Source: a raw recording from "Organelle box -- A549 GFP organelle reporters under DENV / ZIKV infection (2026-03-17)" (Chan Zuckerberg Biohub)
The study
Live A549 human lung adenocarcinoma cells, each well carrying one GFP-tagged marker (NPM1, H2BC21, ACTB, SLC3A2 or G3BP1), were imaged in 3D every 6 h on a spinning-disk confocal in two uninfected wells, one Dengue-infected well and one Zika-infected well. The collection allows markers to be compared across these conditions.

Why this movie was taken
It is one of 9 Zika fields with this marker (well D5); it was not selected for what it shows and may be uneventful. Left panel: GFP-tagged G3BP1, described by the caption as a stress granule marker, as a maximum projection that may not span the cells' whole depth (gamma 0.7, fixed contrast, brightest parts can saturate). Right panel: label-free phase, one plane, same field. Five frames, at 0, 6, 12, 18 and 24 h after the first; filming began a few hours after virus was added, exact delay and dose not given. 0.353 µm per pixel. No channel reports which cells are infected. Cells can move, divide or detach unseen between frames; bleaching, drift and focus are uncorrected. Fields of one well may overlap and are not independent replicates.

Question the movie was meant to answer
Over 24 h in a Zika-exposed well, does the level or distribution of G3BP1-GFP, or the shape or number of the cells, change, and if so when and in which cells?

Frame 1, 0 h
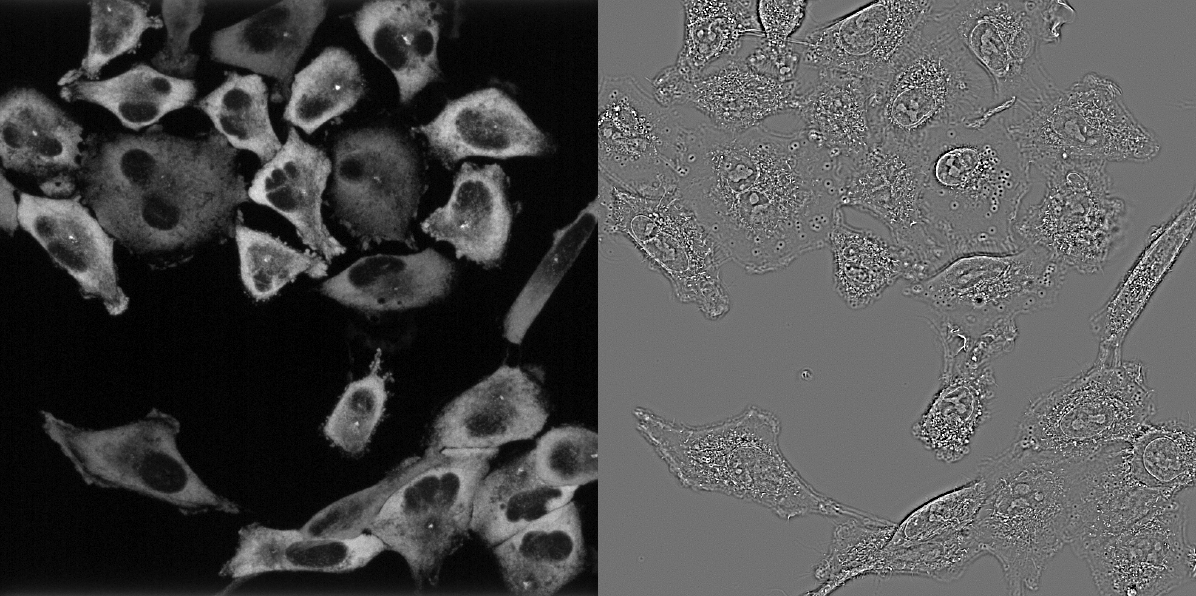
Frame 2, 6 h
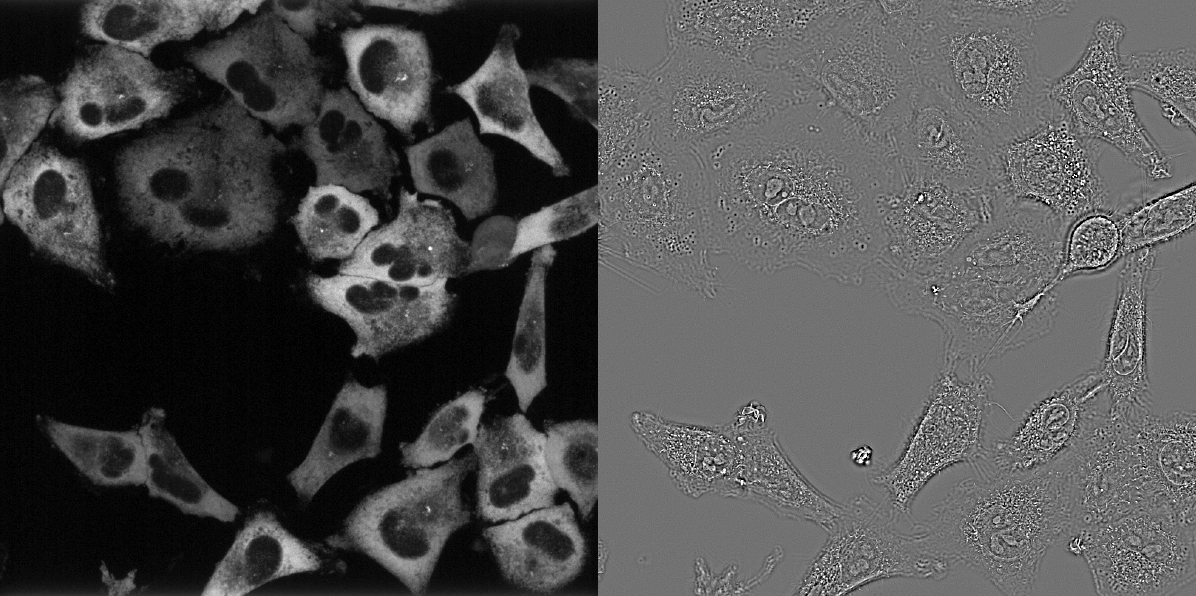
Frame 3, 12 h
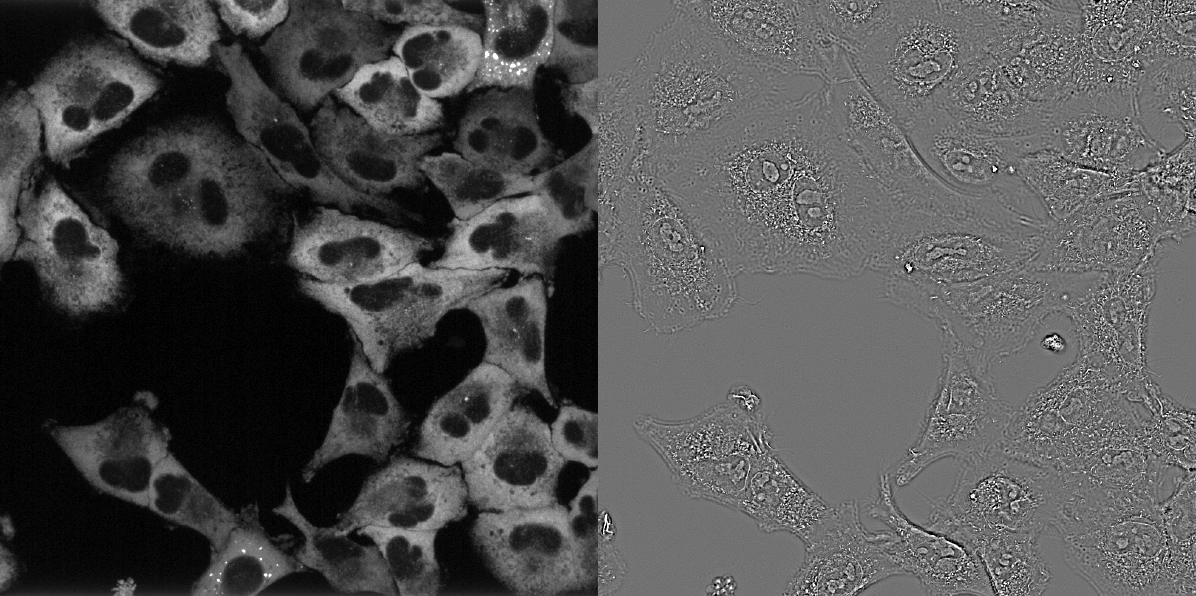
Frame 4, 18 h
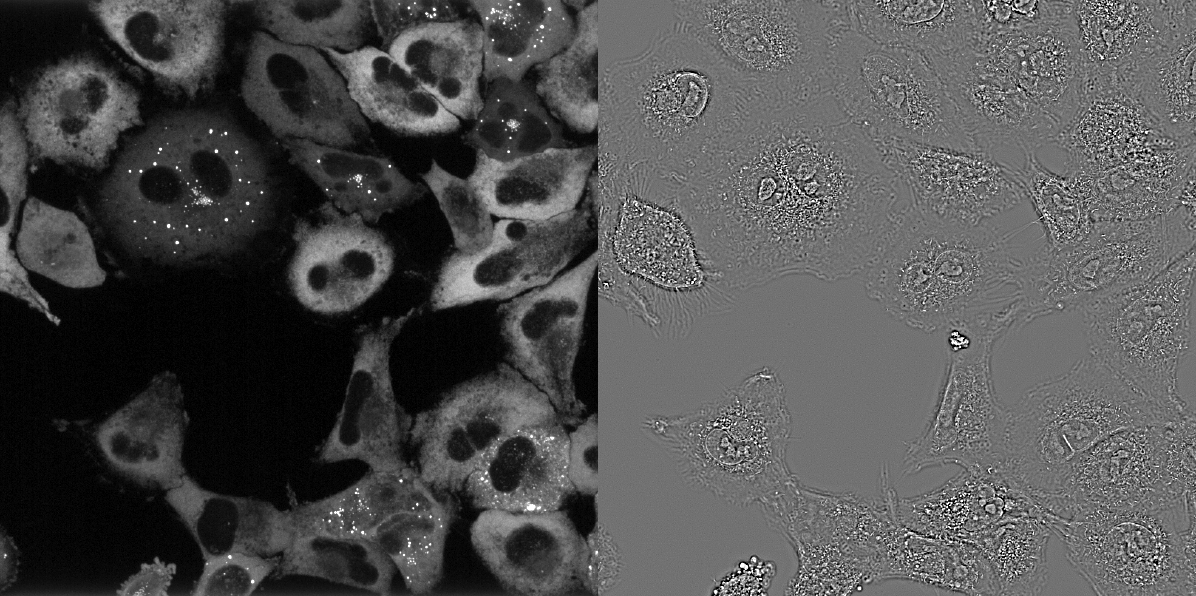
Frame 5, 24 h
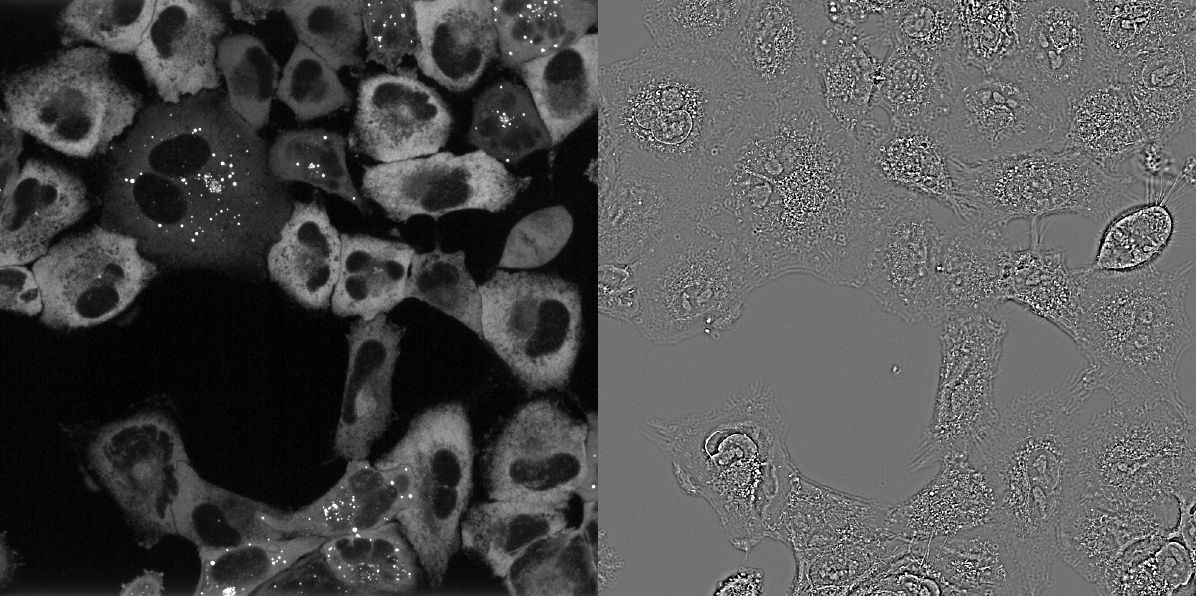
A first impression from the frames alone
Stress-granule-like G3BP1 condensation starts in two cells at 12 h, reaches about eight by 18 h, then levels off and persists. The frames show G3BP1-GFP smooth apart from small baseline puncta at 0 and 6 h, many bright puncta in two cells at 12 h, about eight such cells at 18 h, and about the same number at 24 h. The earlier notes record no such cell in the uninfected fields. G3BP1 condensation with stalled mRNAs is the established stress-granule readout. Staggered onset fits cells crossing a PKR or PERK threshold one by one; that is inference. The levelling off is less expected: either only a subset can respond, or new responders balance cells that dissolve their granules. Six-hour sampling cannot tell persistence from repeated cycles.

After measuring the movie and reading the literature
Zika-exposed cells gather G3BP1 into lasting dots
In three filmed fields of one Zika-exposed well, lung cancer cells began one after another, from about 12 hours into filming, to gather the protein G3BP1 into small bright dots, which 8 of 9 followed cells still showed six hours later, while two uninfected fields showed no dot-filled cell by eye; what the dots are was not tested.

What was not tested comes first. No stain or channel shows infection, RNA, p-eIF2α, RNase L activity or a second granule protein, and frames are six hours apart. Cause and granule identity are therefore inference.

Seen. At 0 and 6 h G3BP1-GFP fills the cytoplasm, with a few juxtanuclear spots. At 12 h two cells are full of bright puncta, at 18 h about nine, at 24 h about eight. Grouped puncta number 17, 3, 39, 175 and 154. The binucleate cell has none detected at 6 and 12 h, with a faint speckle visible by eye at 12 h, then 35 and 44.

Repeats. Two of two other fields of the same Zika well also start at 12 h, and one Dengue field follows later and more weakly. In two of two uninfected fields no cell is full of puncta by eye. The detector is not silent there: 11-14 grouped puncta at 0-6 h, 0-9 later, and one small unresolved cluster at 18 and 24 h. One well per virus means a well effect is unlikely but open.

Levelling off. It fails in two of two other Zika fields (285 to 371; 377 to 557). Here the flat count mostly reflects the same cells: eight of nine still have puncta six hours later, matched mainly by position. One cell, if matched correctly, goes from 28 to 1.

Could the processing produce it? Fixed contrast, and smooth neighbours in the same frame, exclude the projection or display as the cause of onset. But the maximum projection may miss depth, so an apparent loss could be puncta leaving the slab; overlap, reduced size and saturation can merge or enlarge puncta, so sizes are soft.

Identity. The reader assumed PKR/PERK stress granules. p-eIF2α is reported in 30-40% of WNV- or Zika-infected A549. Yet wild-type A549 are said to make only RNase L-dependent bodies in response to dsRNA, and the nearest paper's Zika images are from RNase L-knockout cells. The small, lasting puncta (median 0.75 µm²) allow either. Against RNase L bodies, puncta grew rather than shrank in two of three cells or groups followed for size from their first appearance. I give 45% to stress granules and 40% to RNase L bodies; G3BP1 alone cannot decide.

Novelty. No paper comes with the record. The nearest opened, PMC10830107, shows Zika-induced G3BP1 granules in fixed A549; sporadic oscillation in Dengue is already cited. What is left is a live time course with mostly persistent granules in one well. A separate transient class rests on two cells whose puncta are no finer than those of cells at onset, so I rate it at 15%.

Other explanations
1) RLBs rather than stress granules (about 40% against 45%): evidence for and against above; unresolved.
2) Well-level confound (inoculum, medium, position; about 5%): one well per virus, no inactivated-virus control; staggered onset and the Dengue field argue against, not decisively.
3) GFP-G3BP1 level, crowding or ageing (about 2%): uninfected fields at 24 h cover more area (40942 and 32788 µm² against 26854 in the main movie) without punctum-filled cells; both dim and bright cells respond.
4) Dying cells or debris (about 2%): some blebbing cells in ZIKV_4 hold a bright mass, but most punctate cells are spread and intact.
5) Projection, focus or display (about 1% for the onset): neighbours in the same frame stay smooth. It remains a real rival for the two apparent losses and for punctum size, see below.
6) Replacement of dissolving cells by new responders as the cause of the plateau: about 1 loss in 9, so mainly the same cells; cycles shorter than 6 h are not excluded.

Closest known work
Nearest: PMC10830107 (opened): A549, Zika, G3BP1, fixed at 24 h; 10% of Zika- and 40% of WNV-infected cells have granules, nearly all p-eIF2α positive; the Zika images are labelled RNase L-KO; wild-type said to make RLBs. Same virus, cell type and protein; left over here is the live cell-by-cell time course.
PMC13288479 (opened): p-eIF2α in 30-40% of WNV/Zika A549, G3BP1 granules in about 30% of WNV A549, fixed.
PMC7008361 (opened): RLBs against stress granules, live after poly(I:C), with A549 and U-2 OS; no flavivirus course in the passages read.
PMC6613768 (opened): Huh7, about 10% of Zika-infected cells with TIA-1 granules, 1-25% by marker.
PMC5531678 (opened): Vero, 0% in unstressed Zika-infected cells; conflicts, other cell type.
PMC5225315 (opened): Huh7, small granule-marker foci in about 55% with Zika; cites few sporadically oscillating granules in Dengue (Ruggieri 2012, not opened).
PMC8177694 (opened): Dengue in wild-type A549, 48 h, RNase L frequently but variably active.

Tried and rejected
First spot detector with a median background marked cell edges and gave hundreds of false spots in uninfected fields; replaced by a top-hat detector, overlaid on images. Cluster counting merges touching cells (ZIKV_4 11 then 8 clusters while puncta rise 360 to 503; ZIKV_7 11 then 10), so it was not used as evidence of a plateau elsewhere. Shrinkage of puncta to RLB size, suggested by eye in ZIKV_7: not supported by areas, which rise. Preferential response of dim cells: not supported, cytoplasm 0.10-0.33 in responders and a dim granule-free cell at 0.14. Cytoplasmic texture: 0.12-0.21 in both groups, no difference. Loss of diffuse GFP in the binucleate cell (0.130/0.109/0.098) is confounded by bleaching and spreading, and another responder rises 0.109 to 0.118 and 0.103 to 0.109 is seen in a third. A folder 'other6' of unidentified frames had 0-3 grouped puncta at 12-24 h, but I did not open it by name and do not count it. Infected-cell fraction: no channel.

